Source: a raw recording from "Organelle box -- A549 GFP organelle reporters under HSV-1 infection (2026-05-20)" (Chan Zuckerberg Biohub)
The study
Live A549 human lung adenocarcinoma cells, each well carrying one GFP-tagged organelle marker, were left uninfected or given mCherry-tagged herpes simplex virus 1 (HSV-1) at MOI 3 and imaged on a spinning-disk confocal.

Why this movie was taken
It is one of 16 fields from infected well C3, part of a collection covering eight markers; 9 uninfected fields (well D3) share this marker. It was not chosen for what it shows and may be uneventful. Four panels show one field. Top left: GFP-COG8, a Golgi apparatus marker (maximum projection, which may not span the cells' whole depth). Top right: label-free phase, one plane. Bottom left: the virus's mCherry, which fills infected cells, one plane. Bottom right: Hoechst (DNA), one plane. Only 8 frames, at 0, 3, 6, 9, 12, 15, 18 and 21 h after virus addition; cells can move, divide or detach unseen between them. Scale 0.349 µm per pixel. Fluorescence has fixed contrast and gamma 0.7; the brightest parts can saturate. Bleaching, drift and focus are uncorrected. Fields of one well may overlap and are not independent replicates.

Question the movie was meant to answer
Do the COG8 signal, cell shape, nuclei and viral mCherry change over 21 h after virus addition, and if so, when and in which cells?

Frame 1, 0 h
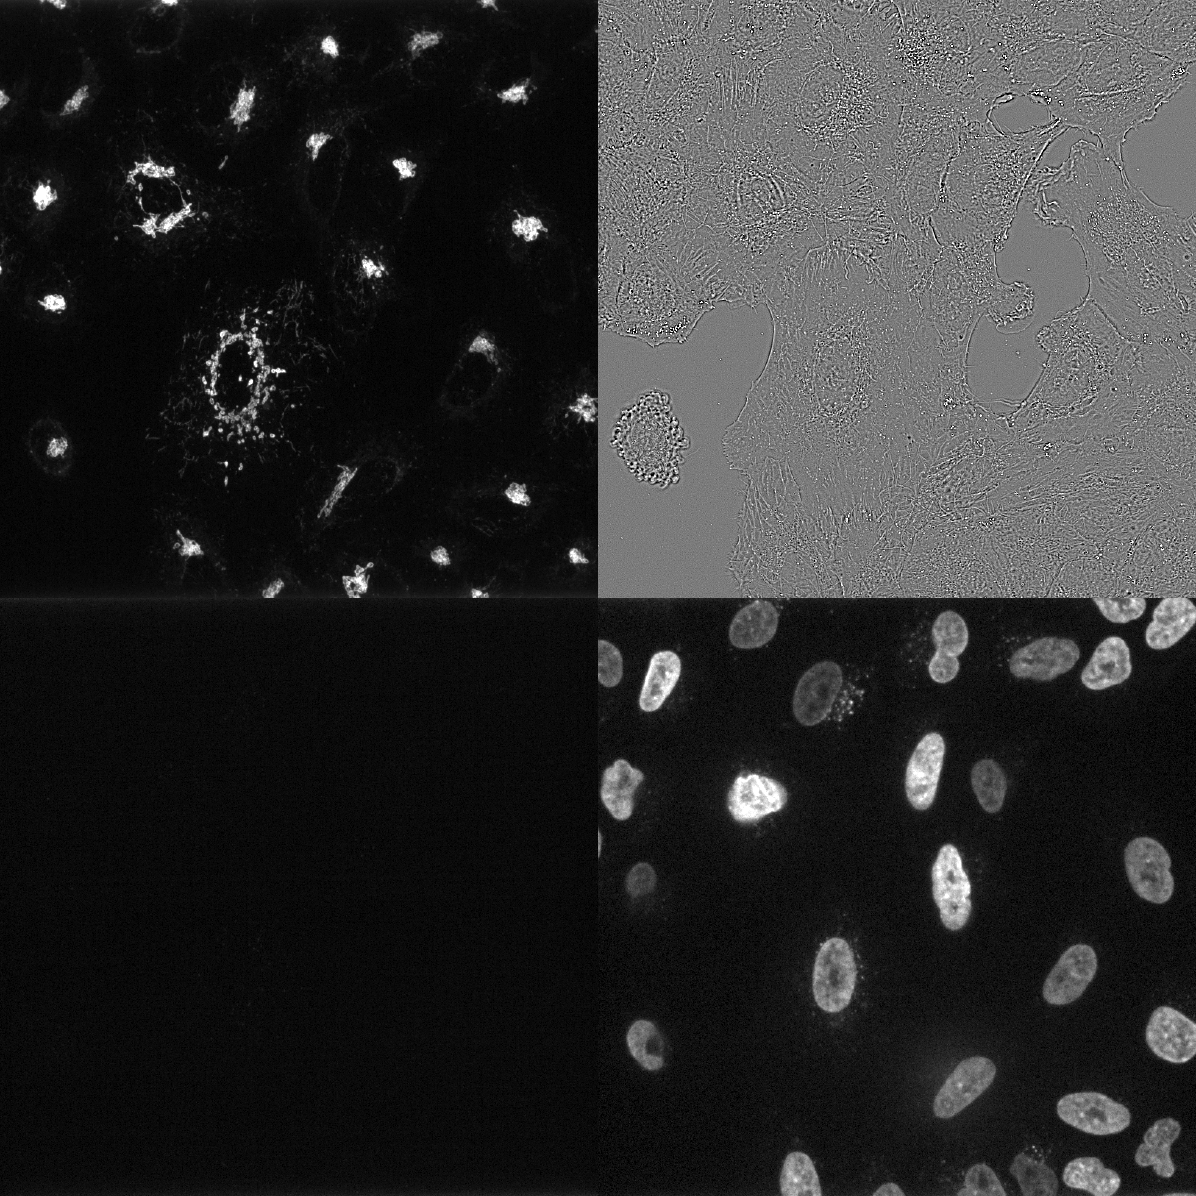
The system is a sheet of A549 lung epithelial cells, in which GFP-COG8 marks the Golgi. COG8 belongs to the COG complex, which tethers vesicles recycling enzymes back through the stacks, so its pattern reports where Golgi membranes lie and whether the complex stays on them. In other work, HSV-1 capsids ride microtubules to the nucleus, where viral DNA is transcribed and replicated; new capsids later acquire envelopes from trans-Golgi and endosomal membranes. The experiment asks whether infection reorganises this Golgi as mCherry appears. At MOI 3, most cells should receive virus if the titre holds here.

At this point no cell shows viral mCherry above background, as expected before viral gene expression. Most cells keep a compact Golgi beside the nucleus, consistent with gathering by microtubules at the centrosome. Two differ already: a very large, spread cell has Golgi fragments and tubules encircling its nucleus, and another has a ring around a bright, creased nucleus, possibly nearing mitosis. Since these precede mCherry, a dispersed Golgi alone cannot be taken as a sign of infection. The cells are mostly flat and joined around open gaps, though one isolated cell is already contracted and granular. Most nuclei are smooth interphase ovals, with a few lobed.

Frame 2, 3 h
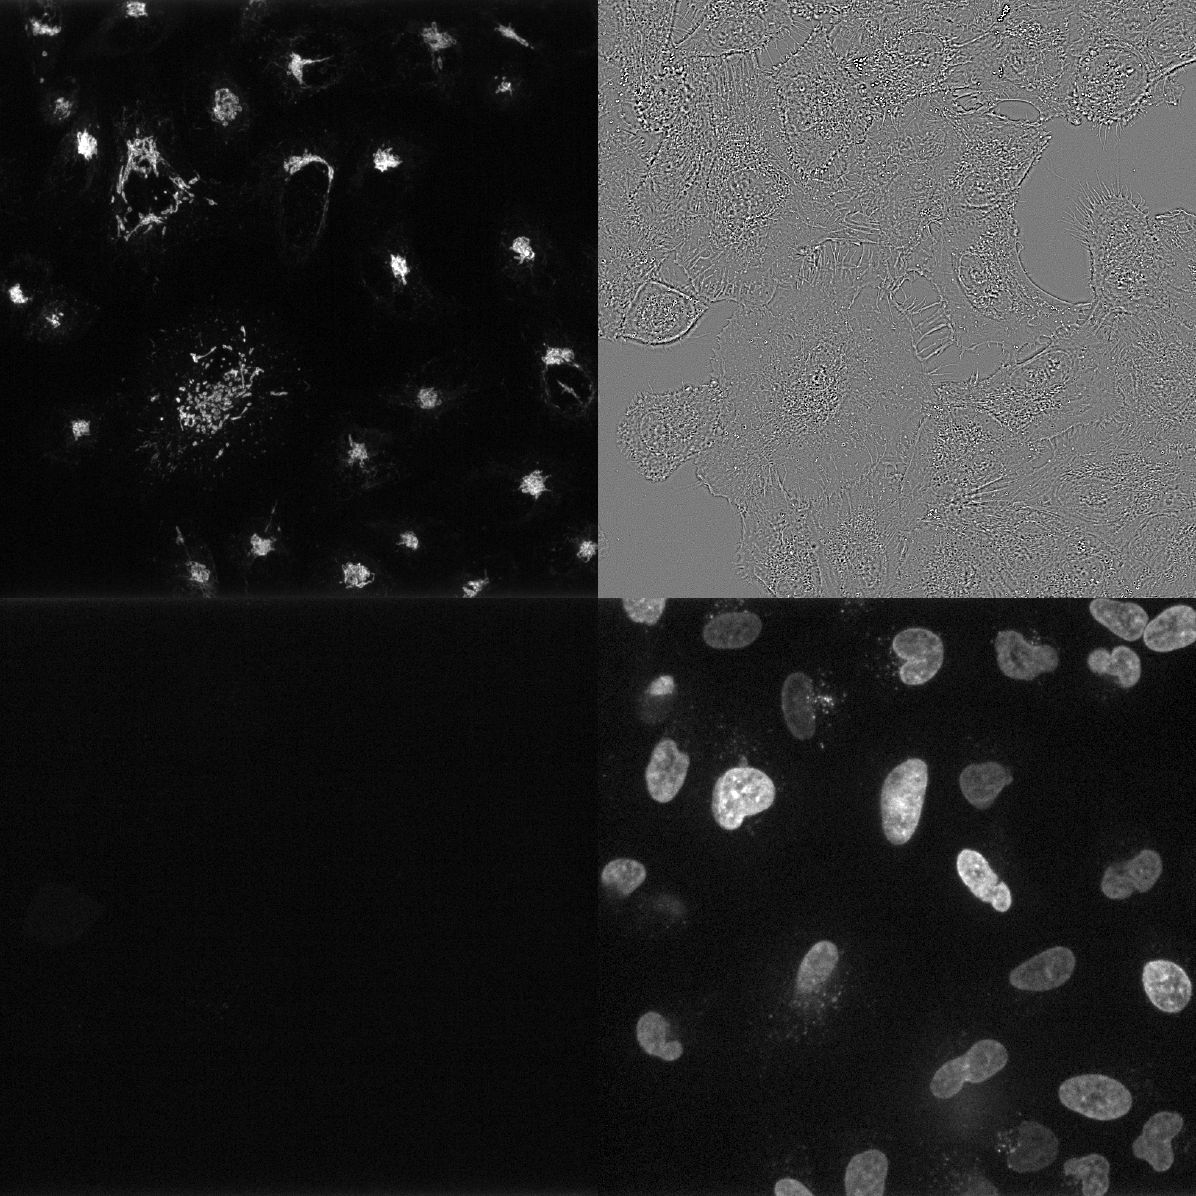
Viral gene expression is probably just becoming detectable: one compact cell at the edge of a gap carries very faint mCherry. Its outline is sharply refractile and its nucleus blurred, suggesting that it has rounded up out of the focal plane, so thickness may add to this weak signal. Its Golgi is small and slightly scattered. The other cells show no clear mCherry, which does not exclude infection.

Most Golgi remain juxtanuclear, but some are looser or extend as thin arcs along the nuclear rim, as they also do in uninfected fields. In the giant cell, the ring has become a fragment cluster over and beside one end of the nucleus, so the elements moved without reuniting. The other ringed cell still has one interphase nucleus and its own Golgi, which weakens my suggestion that it was nearing mitosis.

More nuclei are now notched or bilobed, about half against under a third at 0 h. A second infected field changes the same way while two uninfected fields imaged on the same schedule show no consistent rise, so early infection is a likelier cause than imaging stress, although these are single wells. The isolated contracted cell has respread and reached its neighbour, so its earlier rounding was reversible.

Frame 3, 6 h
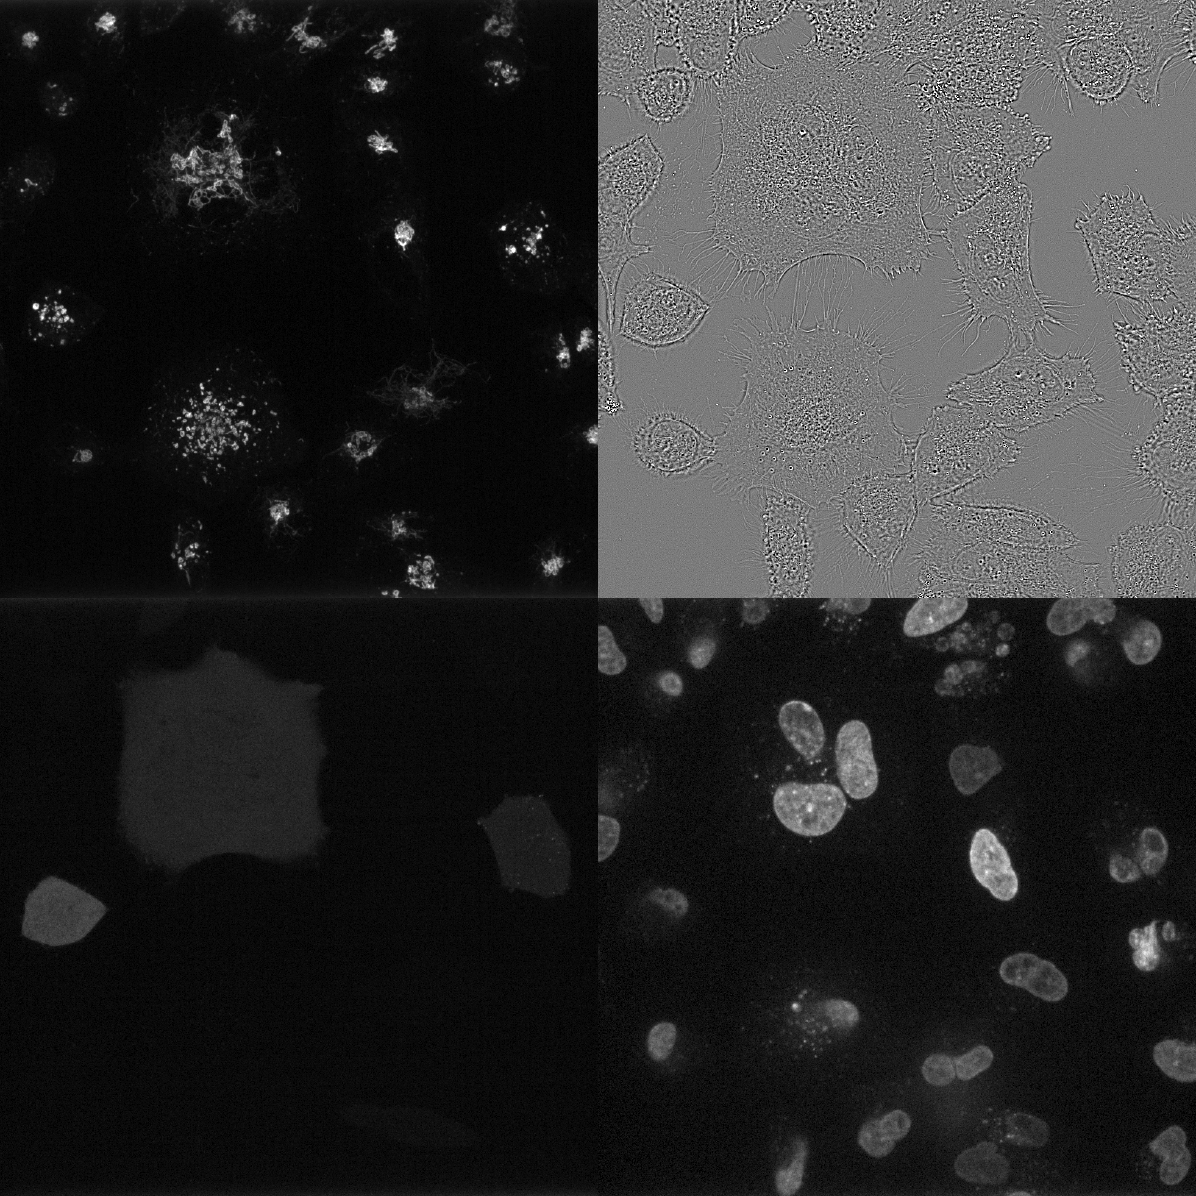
Viral gene expression is now clear but uneven, and three neighbouring cells have almost certainly fused. The compact cell with the faint earlier signal has the brightest mCherry, confirming its infection, and a broad cell, another at a gap and, barely, an elongated cell have also turned positive. The broad cell holds three nuclei in one even mCherry field around a single tangled Golgi. At 3 h this place held three separate cells, the ringed cell and two neighbours, each with one nucleus and its own Golgi, and neither neighbour is found elsewhere now. The dimmest of the three nuclei has about doubled its Hoechst while the two bright ones lost about a third, as if dye had been shared through a common cytoplasm. A failed division of the ringed cell would not explain the missing neighbours. HSV-1 glycoproteins can drive such fusion, but nothing here shows which molecules did it.

Golgi stacks are breaking up in some positive cells: the compact cell and the gap cell carry scattered round COG8 bodies, and the latter's Golgi was compact at 3 h. One of its nuclear lobes now has a dark hollow, possibly a viral replication compartment excluding chromatin.

Cells have retracted, leaving thin fibres across gaps that have about doubled in area, and several nuclei look fragmented. Uninfected cells imaged on the same schedule close their gaps instead, so infection below mCherry detection probably explains retraction of mCherry-negative cells better than imaging stress. The giant negative cell's Golgi has become more punctate.

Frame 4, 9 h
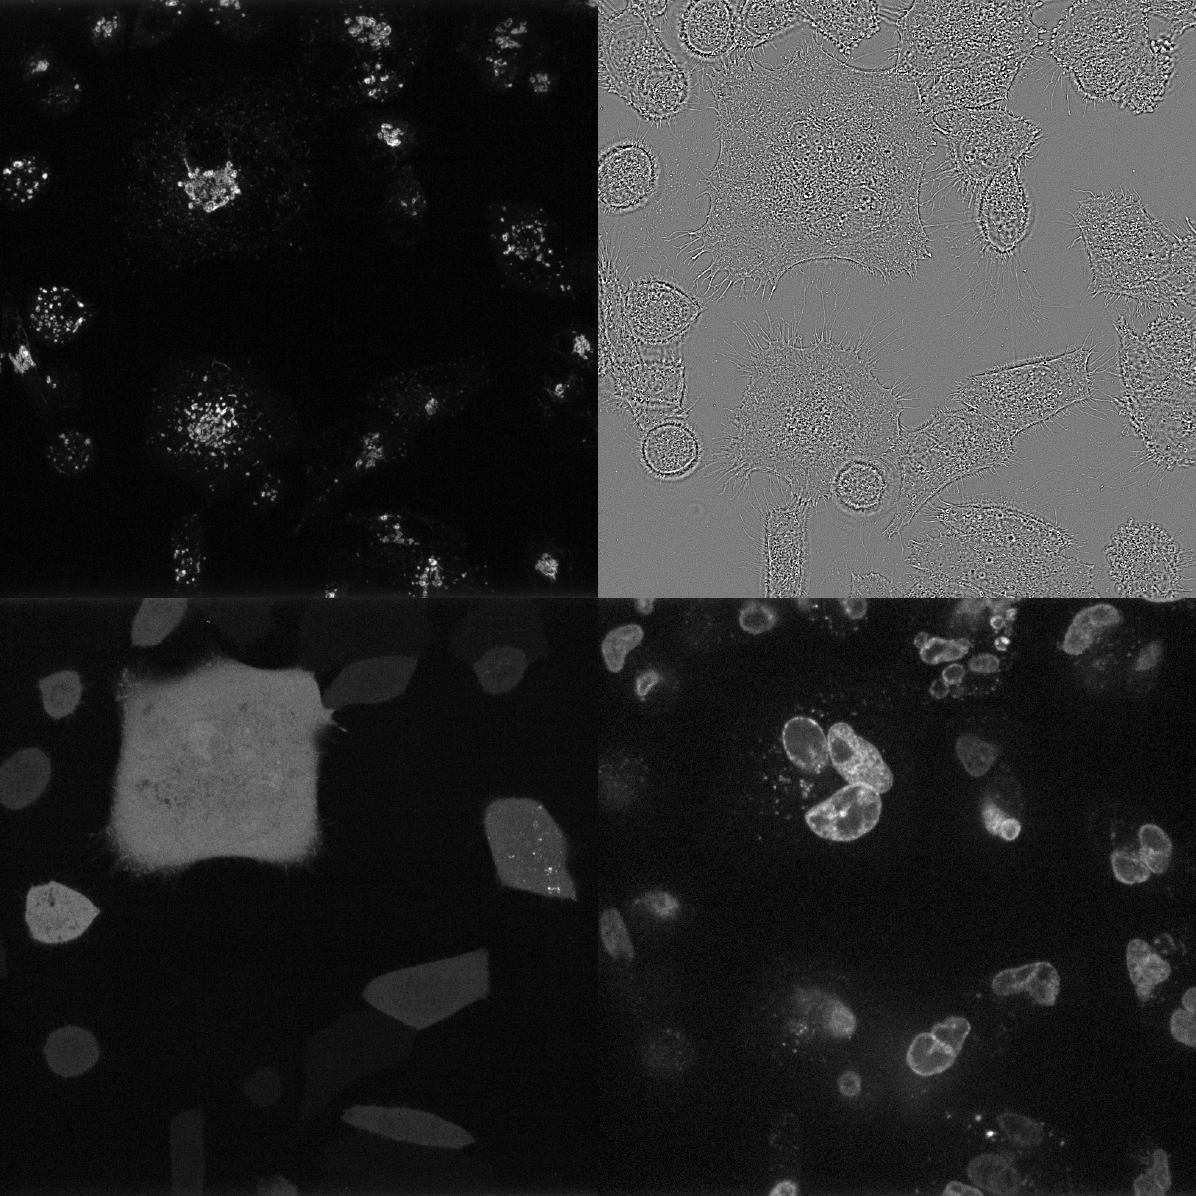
Infection has moved into a phase of strong viral gene expression and, probably, genome replication. mCherry has risen about fivefold in the trinucleate cell and appeared in many others, at levels that suggest staggered starts; in other work, expression onset differs by more than 3 h between cells even at MOI 5 (PMC5671993). The trinucleate cell's nuclei now differ: one is hollow with chromatin at its rim, one has partly cleared, and one stays granular around a single dark hole. Nuclei in the gap cell, in the newly positive elongated cell and in its barely positive partner are also hollow. Replication compartments displacing chromatin would explain this, and the partner shows that it can be advanced while mCherry is very low. The three nuclei have moved into contact, none has joined them, and dimmer neighbours keep sharp borders, so fusion is not visibly spreading.

Golgi tubules are disappearing: the trinucleate cell's network has condensed into a clump amid fine puncta, and the elongated cell's tubular array has shrunk to a dim cluster. Some mCherry-positive cells have rounded up with scattered COG8 bodies.

A spindle-shaped neighbour without clear mCherry has collapsed, its nucleus small and condensed and its Golgi signal diffuse, probably dying. The giant cell remains negative with a dispersed Golgi, as some large uninfected cells also have, so neither change is specific to detectable infection.

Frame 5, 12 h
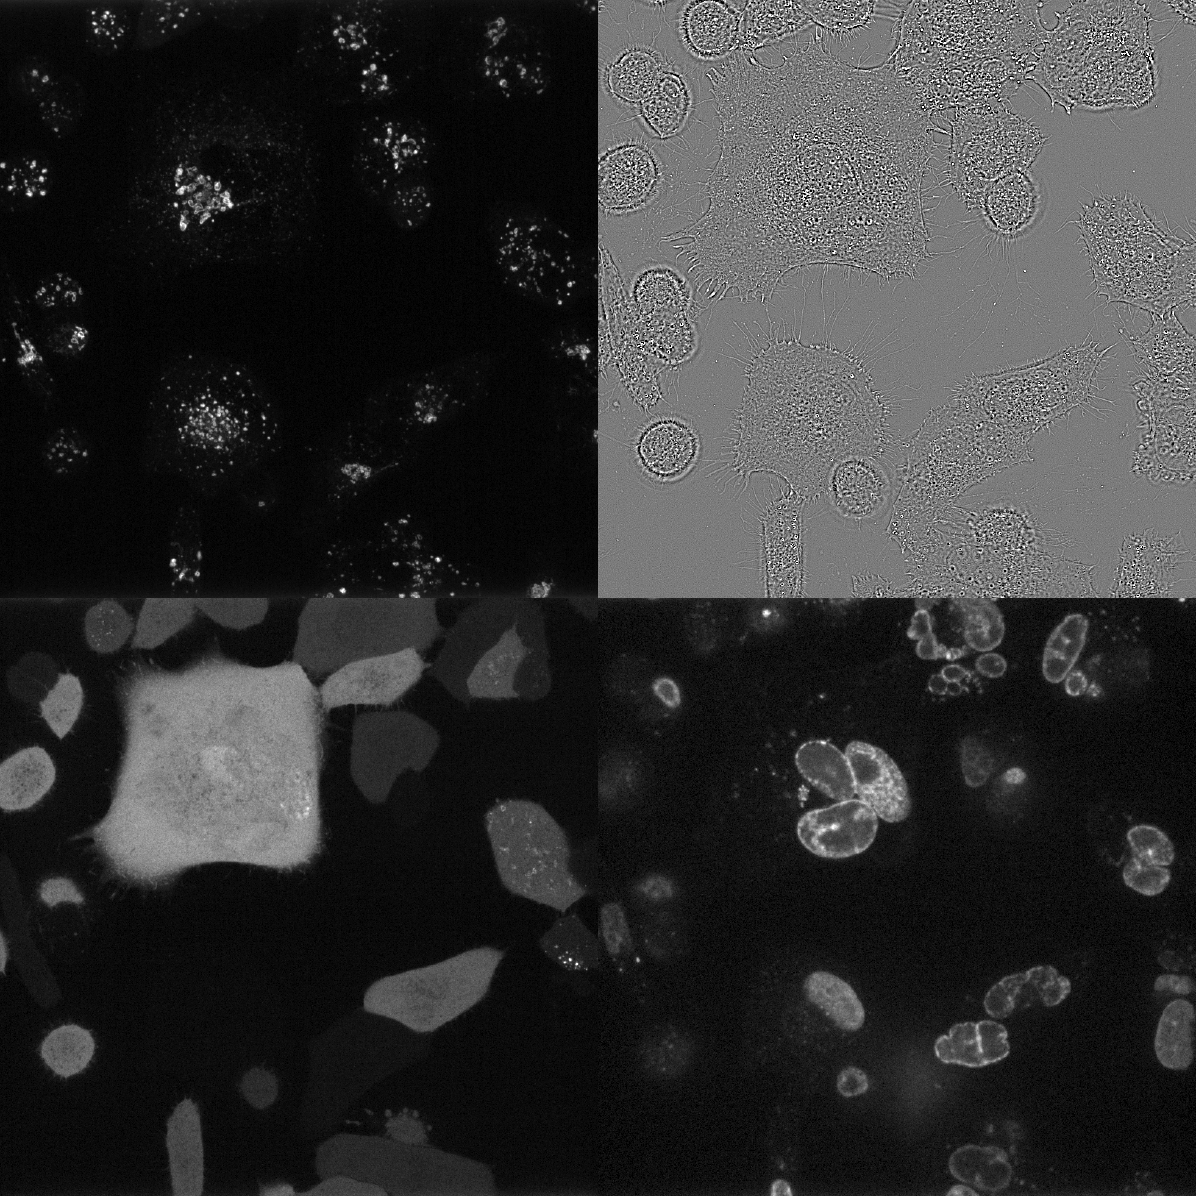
Infection is spreading through the stages already described, with late starters catching up. mCherry rises sharply in cells that were dim at 9 h, including the elongated cell, and more modestly in the trinucleate cell, while several others turn faintly positive. The collapsed cell's upper neighbour links the changes best: its compact Golgi has broken into scattered COG8 bodies as mCherry became detectable. The collapsed cell is itself now just mCherry-positive, and it is round with discrete COG8 puncta, so calling it dying was premature.

The elongated cell's chromatin has become more marginal, and its barely positive partner keeps hollow nuclei beside a compact Golgi. mCherry level therefore does not strictly predict either change. The giant cell, still without clear mCherry, has smooth, evenly textured chromatin despite its dispersed Golgi, favouring a cause other than advanced infection.

Viral mCherry is also concentrating in the trinucleate cell's nuclei. It is about 15% brighter than the cytoplasm over the most hollow one, where it is strongest in chromatin-poor areas, and bright puncta overlie one end of the granular nucleus. Viral protein gathering in replication or assembly sites is one guess. The gap cell's puncta have become more extensive, perhaps viral assemblies or mCherry in endosomes and lysosomes. The trinucleate cell keeps sharp borders, so fusion still is not visibly spreading.

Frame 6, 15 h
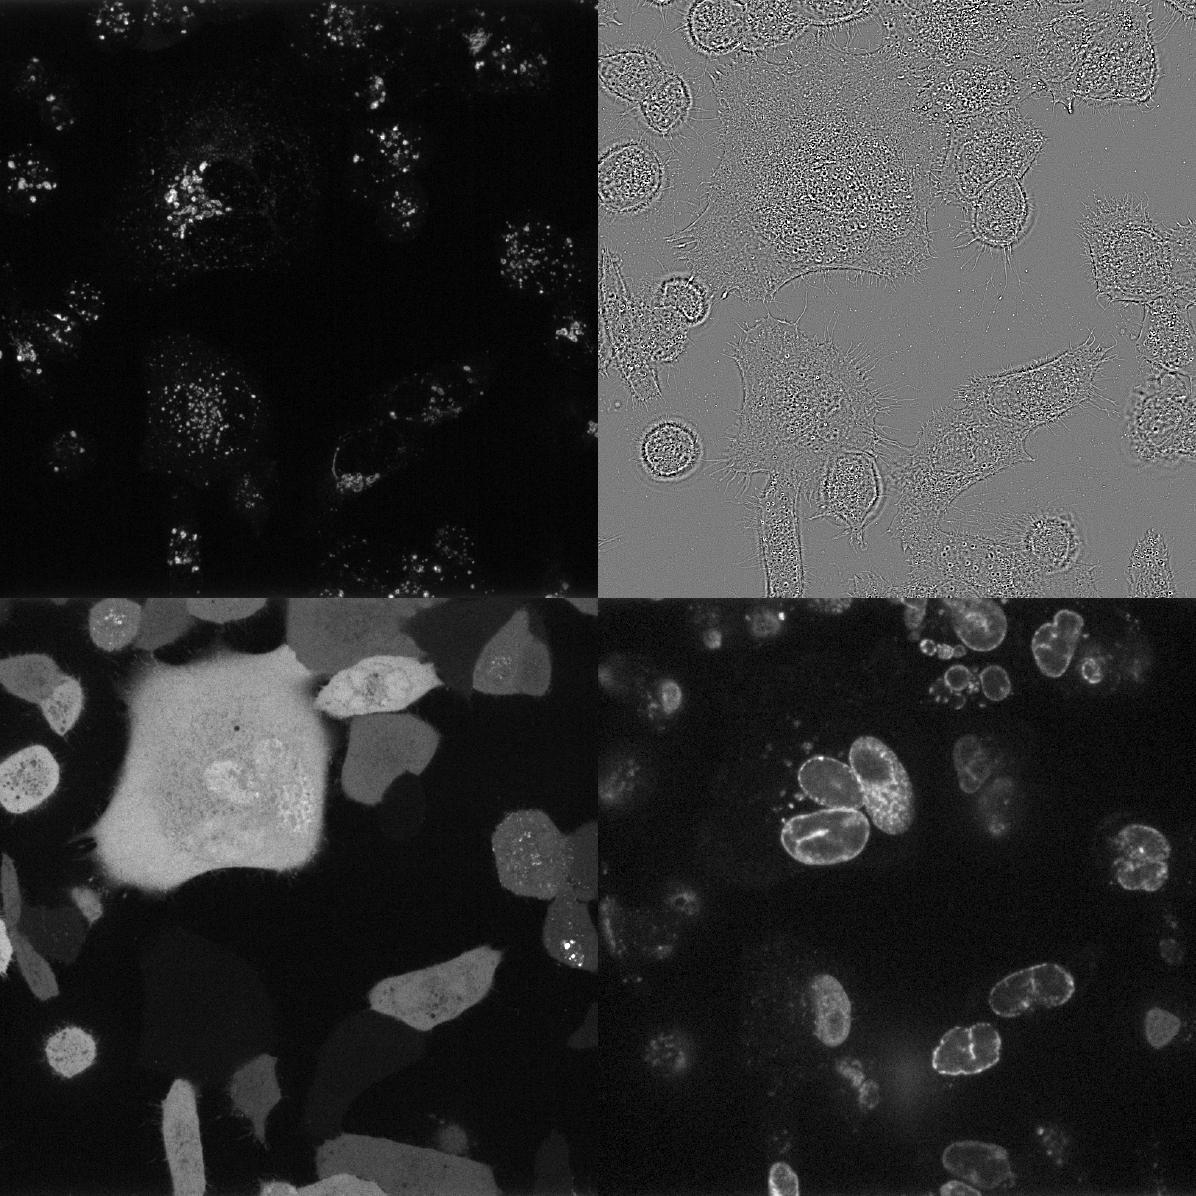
Viral gene expression is reaching the last holdouts. The giant cell, without clear mCherry until now, is barely positive, and its nucleus has darker patches, so infection may now add to the Golgi dispersal it had beforehand. The collapsed cell stays very faintly positive and has elongated, with a broader, less bright nucleus, further evidence against death. The rounded cell beside the giant has also partly respread as its mCherry rose.

COG8-bearing membranes are reorganising around nuclei: the elongated cell's cluster has spread along its nucleus, while its partner keeps a compact Golgi but gains a thin COG8 line around part of the nuclear rim. Golgi tubules wrapping the nucleus, or COG8 reaching the envelope, could explain this. Similar arcs beside a compact Golgi occur at 3 h before mCherry and in uninfected cells, so the partner's line alone does not show a viral effect.

Highly mCherry-positive cells now contain more round, mCherry-excluding holes, probably vacuoles or swollen endosomes. In the trinucleate cell, the puncta have extended into a network over the mottled nucleus, and mCherry stays brighter over chromatin-poor areas of the others. Its nuclei also look swollen, with a combined section about a third larger than at 9 h (roughly 1,030 to 1,410 µm²). Growing replication compartments would fit, since nuclear volume rises by 12 to 16 h in infected Vero cells (PMC6832731), although flattening could contribute.

